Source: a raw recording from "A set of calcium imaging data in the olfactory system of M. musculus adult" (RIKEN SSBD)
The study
In vivo two-photon GCaMP imaging (Olympus FV1000) at several stages of the adult mouse olfactory system: sensory neurons, their axon terminals in glomeruli, and mitral/tufted (M/T) cells. The collection was made to compare activity during nasal airflow with activity during odors.

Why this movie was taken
It is one trial of an airflow series in the same field (anterior4) at rates 50, 100, 200 and 300, with repeats; this is rate 200 (probably mL/min), trial 2. It shows M/T cell dendrites in olfactory bulb glomeruli. GCaMP brightens when calcium rises; the variant and mouse line are not given. Left: gray fluorescence, fixed contrast, lightly smoothed. Right: dF/F of the same field against the mean of 0-9 s, 4 µm blur: black no change, red +30%, yellow +80%, white +150% or more, blue -25%, cyan -50%. Field 509 x 509 µm, 1.99 µm per pixel. 104 frames, 0.429 s apart, 0.0-44.2 s of a 45 s recording, 3-frame running mean. Airflow times are not recorded; onset near 13 s is inferred from other sampled trials, offset unknown. No motion or bleaching correction; sniffs are not resolved and flicker may be aliasing.

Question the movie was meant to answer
Does M/T dendrite calcium change during nasal airflow without a named odor, and if so where, when and in which direction?

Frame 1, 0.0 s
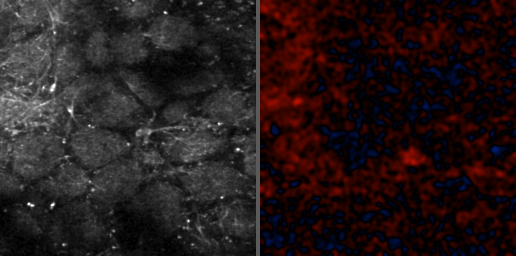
Mitral and tufted cells are the olfactory bulb's output neurons. Each typically sends one apical dendrite into one glomerulus, where its tuft receives glutamate from sensory axons that share an odorant receptor. Periglomerular and short-axon cells shape that input with inhibition, so dendritic calcium, reported by GCaMP, reflects the balance of sensory drive, inhibition and the cell's own firing.

Here the tufts fill roughly rounded glomeruli with fine, GCaMP-labelled neuropil. The dark seams between them probably hold unlabelled juxtaglomerular cells and glia. Near the middle of the field, a bright, cell-body-like swelling, perhaps an external tufted cell, extends processes into a neighbouring glomerulus, and a fibre-rich region at one edge contains many resolvable dendrites.

Other work shows that some olfactory sensory neurons respond to mechanical force as well as odorants, so airflow alone could excite or, through local inhibition, suppress individual glomeruli. This trial tests that.

The network is now at rest, well before the inferred airflow. Calcium is mostly close to its baseline mean, with weak, patchy deviations. It is modestly higher in the fibre-rich region and in a small glomerular patch beside the swelling, probably from spontaneous or breathing-linked activity, though uncorrected bleaching or motion could contribute.

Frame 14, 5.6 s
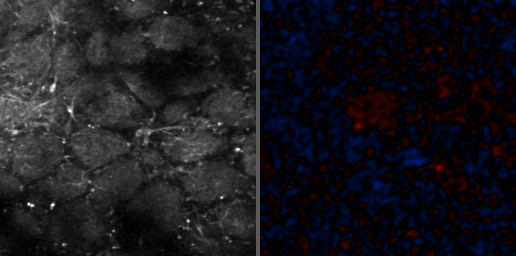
The mitral/tufted network is still at rest, before the inferred airflow, and its tufts fluctuate weakly rather than respond together. The raised signal over the fibre-rich region was nearly gone by 0.9 s and then dipped slightly below the baseline mean. Because it crossed glomerular borders and fell so early, a start-of-scan effect, movement or bleaching now seems likelier than the spontaneous activity I favoured earlier.

The small glomerulus beside the swelling behaved more locally. Its calcium stayed up at 0.9 s, faded by 1.7 s and is now slightly low, as a brief spontaneous or breathing-linked bout would look.

Now a larger glomerulus on the other side of the swelling is weakly raised across most of its tuft area, though it was not at 4.7 s. That match to one glomerulus suggests its dendrites share input, perhaps spontaneous sensory-axon release or external tufted cell bursting. It is faint and just appearing, so aliased breathing remains possible. An airflow response will have to exceed such fluctuations.

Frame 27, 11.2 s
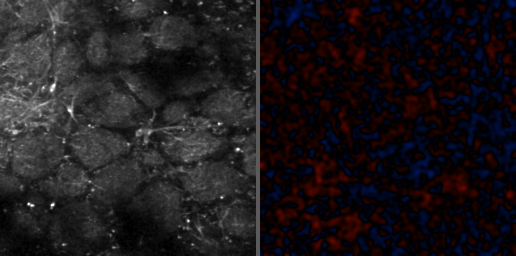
The mitral/tufted network is still at rest, and separate glomeruli take turns showing weak, brief calcium rises. The larger glomerulus that was up at 5.6 s was back near baseline by 6.4 s, so that rise was short. Part of a glomerulus on the far side of the swelling then rose at 6.4-7.3 s, faded by 8.6 s and is weakly up again now. A narrow glomerulus beside the fibre-rich region brightened at 7.3-8.6 s and had subsided by 9.4 s.

Because these rises fall at different times in different glomeruli, movement or one shared breathing rhythm explains them poorly, although aliased, glomerulus-specific breathing phases could contribute. Spontaneous sensory-axon release or external tufted cell bursting, shared among dendrites in one glomerulus and cut short by local inhibition, is a plausible source.

The scattered weak rises now, including several near one edge, stay within this resting range and show no coordinated response ahead of the inferred airflow.

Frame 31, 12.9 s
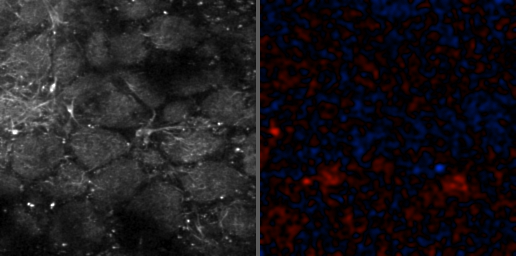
Two separate glomeruli now hold raised dendritic calcium instead of flickering, but the network as a whole has not responded. The far-side glomerulus, already weakly up at 11.2 s, has strengthened in one part of its tuft area. A small, fibre-streaked glomerulus below the fibre-rich region became clearly active by 11.6 s and stays partly raised. A third glomerulus rose around 11.6-12.0 s and had faded by 12.9 s, like the earlier resting bouts.

Both sustained rises began more than a second before the inferred airflow, so ongoing sensory-axon input or external tufted bursting is likelier than an airflow response, unless airflow started early. Local differences in drive or inhibition may explain why only part of each tuft is active.

A compact spot at the fibre-rich region's border brightened by 12.0 s, perhaps a cell body. However, a point-like dip appeared elsewhere and a neighbouring dendrite sharpened simultaneously, so slight movement or refocusing could explain it. The faint dips in several glomeruli are too weak to call inhibition.

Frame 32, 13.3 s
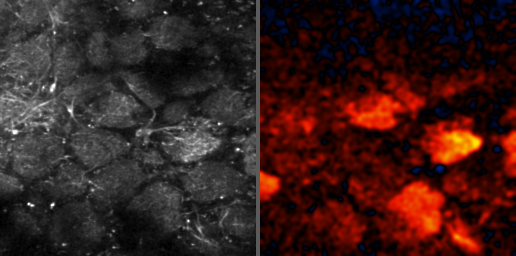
Several glomeruli are now excited together, the first coordinated response in this trial. Between 12.9 and 13.3 s, dendritic calcium rises across much of the tuft area in the glomerulus that receives the swelling's processes, where it is strongest at about +50%, in two others nearby and in patches at the field's edges. The swelling itself is barely raised.

The timing fits the inferred airflow onset, though frame averaging blurs the exact start. Airflow probably drives certain sensory neurons, by mechanical force or trace odors in the air, and their glutamate depolarizes the dendrites sharing each glomerulus. Sharp borders beside nearly silent neighbours argue against movement, although the persistent point-like dip still suggests a slight focus shift. The weaker rise across much of the neuropil could be mild excitation or out-of-focus signal.

The two glomeruli I called sustained at 12.9 s hold roughly +10% and are not among the strong responders, so theirs were probably resting bouts. The rise grades from strong to absent in the direction the laser scans, so glomeruli on the silent side were probably read before the input arrived; their quiet shows neither delay nor inhibition.

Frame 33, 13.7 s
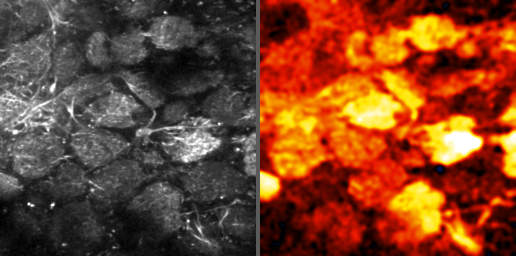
Airflow-linked excitation has spread within one frame from a few glomeruli to much of the network. The glomerulus receiving the swelling's processes averages about +135%, partly at the display's ceiling, and the other early responders have climbed too. Many that were nearly silent at 13.3 s, including a cluster along one side, now approach +80%. Their lag follows the order in which the laser reads the lines, so it is mostly read-out timing. Unchanged glomerular borders and brighter raw fluorescence argue against a focus shift.

Dendritic shafts also gain calcium, notably the process running from an adjoining glomerulus toward the swelling, consistent with strong tuft depolarization or backpropagating spikes. The swelling itself has reached about +50%, so it trails its tuft by less than half a second.

Sensory axons converging on each glomerulus probably deliver glutamate nearly synchronously, amplified by external tufted cells. Other work found airflow responses in sensory axons of about half of glomeruli but in mitral dendrites of about 80%, which suggests amplification beyond the axons [PMC13116878]. Unequal rises between side-by-side glomeruli, read at the same moment, suggest differences in receptor sensitivity or local inhibition.

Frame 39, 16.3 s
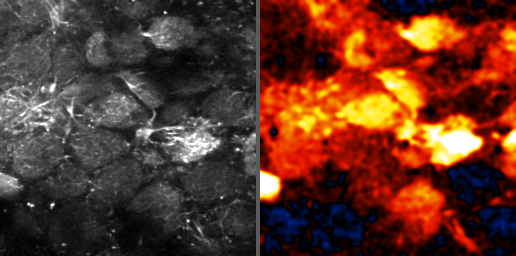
The airflow-linked response peaks and then separates into lasting excitation, decay and probable suppression. Dendritic calcium peaks around 14.6 s, about 1.3 s after the first coordinated rise, when many glomeruli reach the display ceiling, among them the large one beside the fibre-rich region and the kidney-shaped one. It then falls at different rates. The glomerulus receiving the swelling's processes and one at the field's edge still reach the ceiling, while several below the fibre-rich region have lost most of their rise. Sensory-axon drive probably persists unequally, with adaptation, presynaptic inhibition or declining airflow ending the weaker responses.

The swelling climbs to about +145% by 14.6 s, close behind its target tuft, and remains above +100%.

Several weakly responding glomeruli fell below baseline, the first around 14.6-15.0 s, but only by roughly 5%. They include the far-side glomerulus, beside the strongest responder, which had bouts at rest, so its dip may partly be loss of that activity. The dips follow glomerular outlines while neighbours stay excited, so bleaching fits poorly. Lateral inhibition is plausible, but imaging of odor responses found that suppressed mitral/tufted calcium nearly always accompanied reduced glutamate input [PMC8059884].

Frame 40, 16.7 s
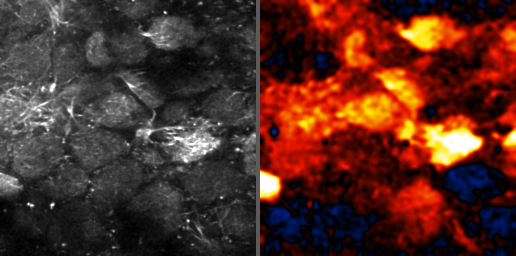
The airflow response keeps sorting glomeruli into persistent, decaying and suppressed groups. Dendritic calcium falls together in the fibre-rich region, the large glomerulus beside it and the kidney-shaped one, from around +80% toward roughly +50-70%. The glomerulus receiving the swelling's processes and the one at the field's edge still reach the display ceiling, which could hide a decline, and the swelling stays raised. Weakening sensory-axon release, through adaptation or presynaptic inhibition, probably lets calcium clear from the moderate responders, with GCaMP's slow unbinding and the frame averaging smoothing the fall.

Suppression becomes clearer in the glomerulus bordering the strongest responder, where the patchy dip now fills most of its outline. The processes look unchanged across this interval, so refocusing explains this deepening poorly. Inhibition recruited by the active neighbour is plausible, but lost tonic sensory input would look the same. Faint new dips above the fibre-rich region remain too patchy to count as suppression.

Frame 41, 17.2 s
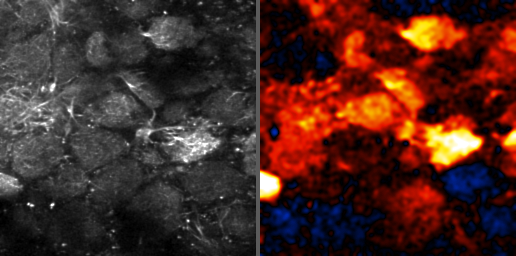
Excitation is now declining across nearly all responding glomeruli, and for the first time the strongest one shows it too. In the glomerulus receiving the swelling's processes, the area at the display ceiling becomes patchy and smaller, so its dendrites are losing calcium rather than holding a plateau. The swelling dims alongside it, as expected if cell and tuft share a fading drive. The large glomerulus beside the fibre-rich region and the moderate responder near the lower edge also lose calcium, while the strong glomerulus at the field's edge stays at the ceiling, which may hide its own fall.

Weakening sensory-axon release remains the likeliest cause. Barely responding glomeruli also slip toward baseline, so some of the loss may be shared, from less out-of-focus signal or a breathing phase.

The suppressed glomerulus beside the strongest responder stays low and slightly more uniform. Its dip thus outlasts the start of its neighbour's decline, which slow inhibition or lost tonic input could explain.

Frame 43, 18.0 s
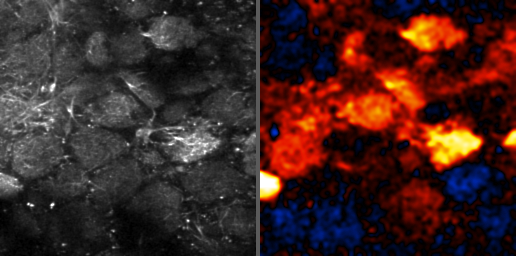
Excitation keeps draining from the responding glomeruli while below-baseline calcium spreads among the weak ones. In the glomerulus receiving the swelling's processes, dendrites have left the display ceiling and average about +90%. The swelling falls further, to about +35%, so it leaves earlier than the tuft it feeds. Its firing may need stronger drive than tuft calcium does, though the tuft also pools other cells' dendrites, and several other tufts decay as fast.

The decline is uneven: the fibre-rich region dims, while the round glomerulus just below it holds its rise and now stands out. The strong glomerulus at the field's edge begins to slip, with about half its area still at the ceiling.

The dips above the fibre-rich region, too patchy to count at 16.7 s, now join across much of two glomeruli, and those near the lower edge fill in. Most are only about 5% below baseline. Lateral inhibition or reduced tonic input could do this, but so many dips appearing as excitation fades also fit loss of out-of-focus signal that had masked them, or slow bleaching.

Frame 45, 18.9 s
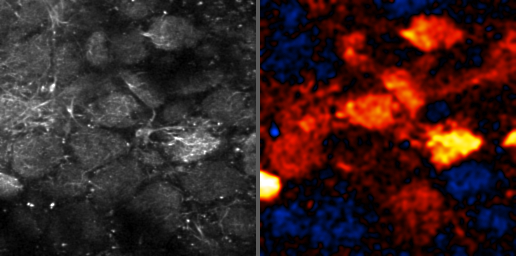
Excitation keeps fading, but at different rates in neighbouring glomeruli. The round glomerulus below the fibre-rich region, which I said was holding its rise at 18.0 s, now loses calcium steadily along with that region, so its hold was only a short lag. The kidney-shaped glomerulus and the obliquely elongated one also dim, while the large glomerulus beside the fibre-rich region barely falls. The strongest responder declines only slightly, and the one at the field's edge keeps slipping off the ceiling but remains the most raised. Since GCaMP unbinding should be similar across tufts, the contrast probably reflects unequal residual sensory drive or presynaptic inhibition.

Below-baseline calcium spreads and joins further above the fibre-rich region, but changes little in the glomerulus beside the strongest responder and near the lower edge. Field-wide bleaching fits that uneven pattern poorly. Above the fibre-rich region, fading out-of-focus signal from its dimming neighbours remains as plausible as inhibition; elsewhere, the steadier dips suggest sustained inhibition or reduced tonic input.

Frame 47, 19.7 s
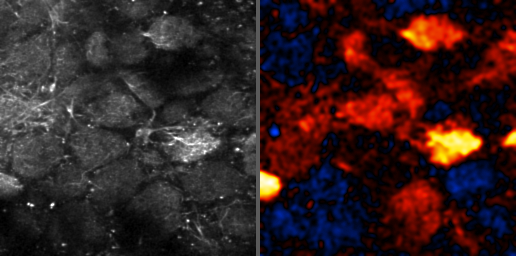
Mitral/tufted excitation is now fading selectively rather than across the network. The large glomerulus beside the fibre-rich region and its obliquely elongated neighbour lose calcium steadily, while the round one below that region falls to only weakly raised. The large glomerulus was therefore lagging at 18.9 s, not holding a lasting stronger drive as I suggested.

Elsewhere, the strongest responder stops declining and brightens slightly, while the kidney-shaped glomerulus and the moderate responder near the lower edge recover a little. A shared bleaching loss would not produce this; continuing sensory input or glomerulus-specific breathing phases could, although the recoveries are small.

Below the round glomerulus, the small, fibre-streaked glomerulus slides below baseline across most of its tuft, while a short dendritic segment at its border stays raised. Lateral inhibition or reduced tonic input is plausible, but fading out-of-focus signal from its dimming neighbour remains possible. The dip beside the strongest responder is steady.

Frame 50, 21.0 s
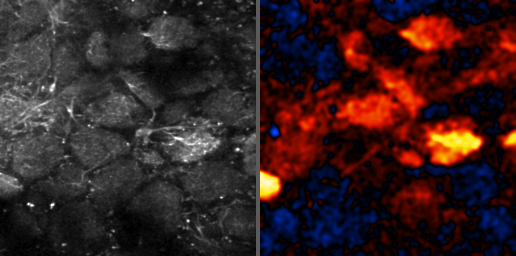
A small glomerulus between the swelling and the strongest responder is excited for a second time, while other responses diverge. Its tuft rose to about +90% in the first wave at 14.6 s and had decayed nearly to baseline by 19.7 s; it now climbs again to roughly +30%, with matching brightening in the raw fluorescence. It is the same glomerulus that was active when the recording began, so this could be another spontaneous bout, renewed sensory input or release from inhibition.

The large glomerulus beside the fibre-rich region and its obliquely elongated neighbour dip slightly, then regain calcium by 21.0 s, so their decline was not one-way. The moderate responder near the lower edge instead loses about half of its remaining rise, making its earlier recovery transient. Opposite changes argue against shared bleaching and suggest separately varying drive or inhibition.

A thin dendrite appears raised below the large glomerulus, but its sharper raw outline makes slight refocusing likely. That could also contribute to the now shallower, patchier dip beside the strongest responder, although fading inhibition is possible.

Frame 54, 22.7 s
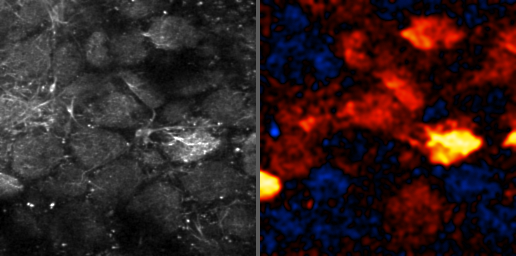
Residual excitation is narrowing toward the glomeruli with the strongest drive. The one receiving the swelling's processes regains dendritic calcium across more of its tuft, to about +90%, while the large glomerulus beside the fibre-rich region falls to roughly +20%, undoing its recent recovery. Its obliquely elongated neighbour dims less. These opposite changes suggest unequal sensory drive or presynaptic inhibition. Processes leading from the swelling also brighten, through either dendritic calcium entry or refocusing.

The small glomerulus that was re-excited at 21.0 s was already fading by 21.9 s and is now only weakly raised, so this second rise was probably a brief bout, like those at rest. The thin dendrite stays visible until 22.3 s, then fades in both raw fluorescence and dF/F. That supports my refocusing reading, but its later timing makes focus a poor explanation for the small glomerulus's decline.

The dips beside the strongest responder and in the small, fibre-streaked glomerulus fill in again. Renewed inhibition or reduced tonic input is plausible, though returning focus may contribute.

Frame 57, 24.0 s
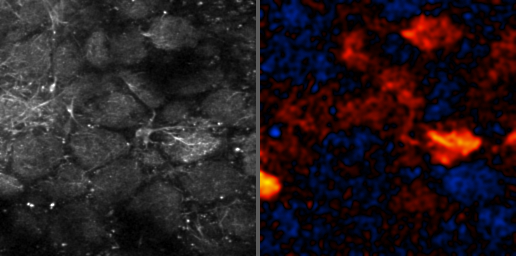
Excitation is now falling together across the responding glomeruli, instead of drifting up in some and down in others. The glomerulus receiving the swelling's processes drops from about +90% to +40%, mostly after 23.2 s, and dims in raw fluorescence. Its recovery at 22.7 s was therefore brief, not a sign of lasting drive. The edge glomerulus falls from about +110% to +60%, while the large glomerulus, its oblique neighbour and the moderate responders fade.

A shared fall about ten seconds after onset suggests airflow has stopped or weakened, cutting sensory-axon release and letting calcium clear. Repeat trials of this field at the same and a higher airflow rate lose their sustained excitation at the same time, so a chance breathing phase or slow adaptation fits less well. The shaft from the oblique glomerulus toward the swelling stays weakly raised as its tuft dims, through slower clearance or a slight focus change.

The dip beside the strongest responder deepens while that in the small, fibre-streaked glomerulus breaks up, so bleaching alone fits poorly. New patchy dips elsewhere could reflect lingering inhibition or lost out-of-focus signal.

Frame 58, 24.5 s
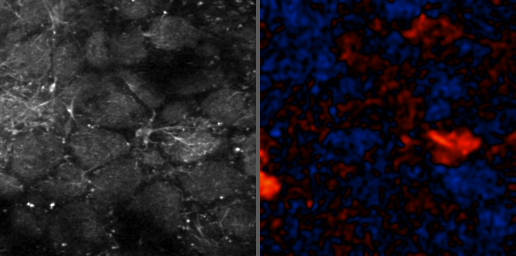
The shared loss of excitation continues, but one glomerulus is already moving the other way. Dendritic calcium falls within one frame interval from about +40% to +20% in the glomerulus receiving the swelling's processes and from about +60% to +40% in the edge glomerulus. Moderate responders dim too, while the large glomerulus fragments at baseline. Near the lower edge, a glomerulus that had been held below baseline since about 15 s climbs through it.

Strong and weak responders decline together as glomerular borders stay in place, as expected if sensory-axon release has dropped and calcium is being cleared. Release of a suppressed tuft at the same moment strengthens the case that airflow stopped or weakened around 23 s, although aliased breathing cannot be excluded from this trial alone.

The shaft toward the swelling and a thick process in the strongest tuft stay raised relative to their surroundings, perhaps because larger dendrites clear calcium more slowly.

Shallow dips spread, filling the outline of a small glomerulus near the strongest responder, but the established dip beside that responder does not deepen. Fading out-of-focus signal thus probably explains some new dips, with lingering inhibition or reduced tonic input possible.

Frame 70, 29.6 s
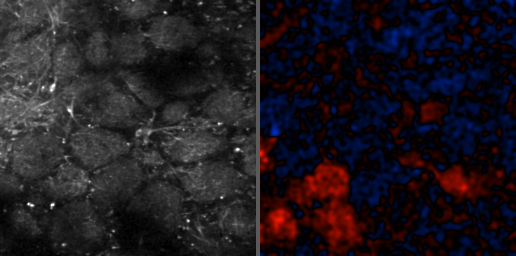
The end of the response hands activity to a different set of glomeruli. The strongest responder is back at baseline by about 26 s and the edge glomerulus nearly so. The two glomeruli near the lower edge leave their dips from about 24 s and settle at roughly +15-20%. The formerly suppressed one beside the strongest responder starts recovering at 24.5 s, crosses baseline near 25.7 s and reaches about +15%; the small, fibre-streaked one reaches about +17% at 29.2 s, and a small round glomerulus near the strongest responder rises weakly, by about 7%. The borders are tuft-shaped.

The suppressed tufts start to recover as excitation collapses, so this looks like an offset response, and their dips were probably real suppression more than lost out-of-focus signal. In repeat trials of this field at all four airflow rates, one lower-edge glomerulus again rises at this time. Odor-offset responses are also known in the bulb, in about 2% of responding glomeruli [PMC3578271]. Fading lateral inhibition or returning sensory input could let tufts overshoot; post-inhibitory external tufted bursting is another possibility. The later, slower rises may instead be resting bouts resuming. Other glomeruli stay slightly low, so suppression alone does not predict rebound.

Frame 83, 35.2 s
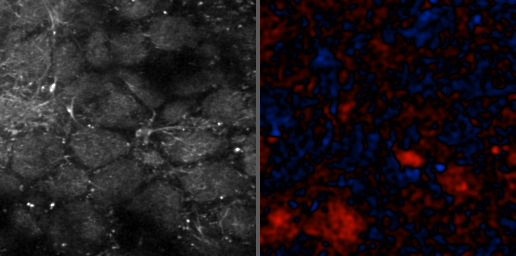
The offset activity is now splitting up: two glomeruli near the lower edge keep their dendritic calcium raised, while other tufts fade or come and go. The lower-edge pair has been raised for about ten seconds, too long for GCaMP's slow unbinding alone, so continuing sensory-axon release or external tufted bursting probably sustains it. The small, fibre-streaked glomerulus instead loses much of its rise by 31.3 s, partly recovers by 33.5 s and is nearly at baseline by 35.2 s. That repeated bout fits waxing and waning drive or inhibition better than a single overshoot, at least in this glomerulus.

The formerly suppressed glomerulus beside the strongest responder declines only slightly and becomes patchy, and the small round one nearby returns almost to baseline. Between the swelling and the strongest responder, the small glomerulus re-excited at 21.0 s is weakly raised by 31-33 s and brightens to about +20% by 35.2 s, also in raw fluorescence, though adjacent dips suggest slight movement contributes. Weak rises elsewhere at 33.5 and 34.3 s vanish quickly, like resting bouts.

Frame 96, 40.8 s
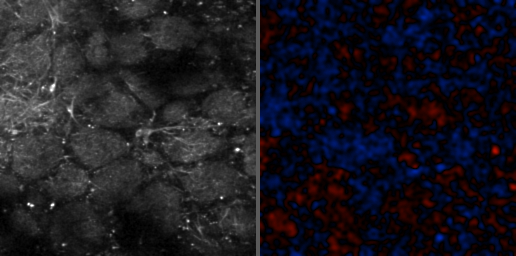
The lower-edge pair now loses the sustained offset activity, leaving brief bouts in a few glomeruli. One member fades from about 37-39 s; the other holds until 39.1 s, then drops to only weakly raised, as if its input or external tufted bursting has waned.

The small, fibre-streaked glomerulus regains calcium across most of its tuft at 36.9-37.8 s and loses most of it by 39.1 s, its third bout since 28 s. The small round glomerulus beside the strongest responder rises to about +15% at 39.1-39.5 s and is already fading. The one between the swelling and the strongest responder peaks near +30% at 38.6 s, then falls. Recurrence at different times in these glomeruli fits returning resting dynamics better than a single rebound, though aliased breathing remains possible; the lower-edge pair's single, long rise still fits an offset response.

Shallow dips, only about 5% deep, spread across the glomerulus abutting the swelling and parts of the fibre-rich region. They could reflect lingering inhibition or less tonic input, but are weak enough that cumulative bleaching or drift explains them equally well.

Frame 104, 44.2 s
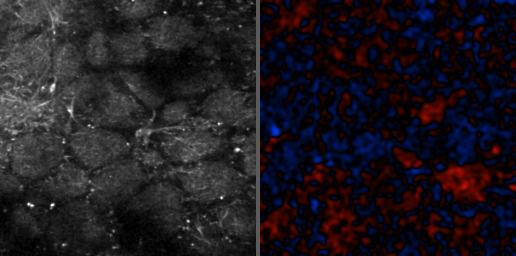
Individual glomeruli are still active in turn as the recording ends, with no renewed network-wide response. The formerly suppressed glomerulus beside the strongest responder gains dendritic calcium from about 42 s, first in part of its tuft and then across most of it, reaching roughly +15%. This second rise, about 20 s after the probable airflow decline, fits recurring sensory-axon input or external tufted bursting better than simple post-inhibitory rebound, as does the fact that the same glomerulus had bouts before the airflow.

The small, fibre-streaked glomerulus has a fourth bout, peaking near 43 s as that rise builds, then subsiding. The small round glomerulus never fully faded, as I implied at 40.8 s, and strengthens again. The one between the swelling and the strongest responder returns weakly by 43.8 s. Different time courses argue against uniform movement, although aliased breathing could contribute.

The dips abutting the swelling and in the fibre-rich region stay within about 5% of baseline and change too little to separate inhibition from bleaching or drift. A paired rise and dip at the fibre-rich border probably reflects slight movement.

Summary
In each glomerulus, mitral/tufted dendrites pool glutamate from sensory axons sharing one receptor, while periglomerular and short-axon cells inhibit them. GCaMP reports the resulting dendritic calcium.

From 0 to 12.9 s, the network rested, with weak, brief bouts in separate glomeruli. From 13.3 s most glomeruli rose within about one frame, and calcium peaked near 14.6 s, with many tufts beyond +150%. Apparent differences in start across the field mostly follow the scan. Probably sensory-axon drive, triggered by force or trace odor, then persisted unequally: from about 15 s, several weak responders fell 5-10% below baseline while strong ones stayed raised.

Excitation drained unevenly until about 23 s, then fell together, as if airflow had stopped. From 24 s suppressed glomeruli recovered, and a lower-edge pair rose to +15-20% for over ten seconds, an offset response. Smaller, separate bouts in other glomeruli continued to 44.2 s and resemble resting activity.

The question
The movie answers largely. Dendritic calcium clearly changes without a named odor: most glomeruli brighten between 13.3 and 14.6 s, far above resting bouts. Well-defined borders, matching raw fluorescence and less than half a micrometre of lateral drift argue against movement. By 18.9 s direction differs by glomerulus: the strongest responders exceed +75%, while weak ones, including a neighbour of the strongest, sit about 5-10% low. Excitation collapses at 23-24.5 s, and different glomeruli are active by 29.6 s.

Five other trials of this field share the onset and the timing of a lower-edge offset rise. The first peak is similar at rates 50 to 300, but the sustained phase grows with rate: around 18-19 s the large glomerulus beside the fibre-rich region is near zero at 50 and 100, about +45% at 200 and +100% at 300. That supports airflow as the driver of the sustained phase. Airflow times and breathing are unrecorded, so force and trace odor cannot be separated, and the rate-independent first peak might be a stimulus-onset effect.

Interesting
1. One lower-edge glomerulus rises as excitation collapses in every trial examined, after a dip in most. Release from inhibition or returning tonic input could do this. In odor work, suppressed mitral/tufted calcium nearly always accompanied reduced glutamate input [PMC8059884], so lateral inhibition should not be assumed. I am fairly sure of the event, unsure of its cause. Test: image glutamate at the tufts, vary airflow duration, and block GABA receptors locally.

2. The glomerulus beside the strongest responder has bouts at rest, joins the onset only weakly, dips by about 10%, then rises after 26 s and again from 42 s. Airflow may silence its resting activity, which later resumes. Confidence is moderate. Test: longer recordings with sniff monitoring and sensory-axon imaging.

3. The swelling trails its target tuft by less than half a second and loses calcium sooner. If it is an external tufted cell, its firing may need stronger drive than tuft calcium does. Confidence is low, because the tuft pools other cells. Test: sparse labelling with fast imaging or patch recording.

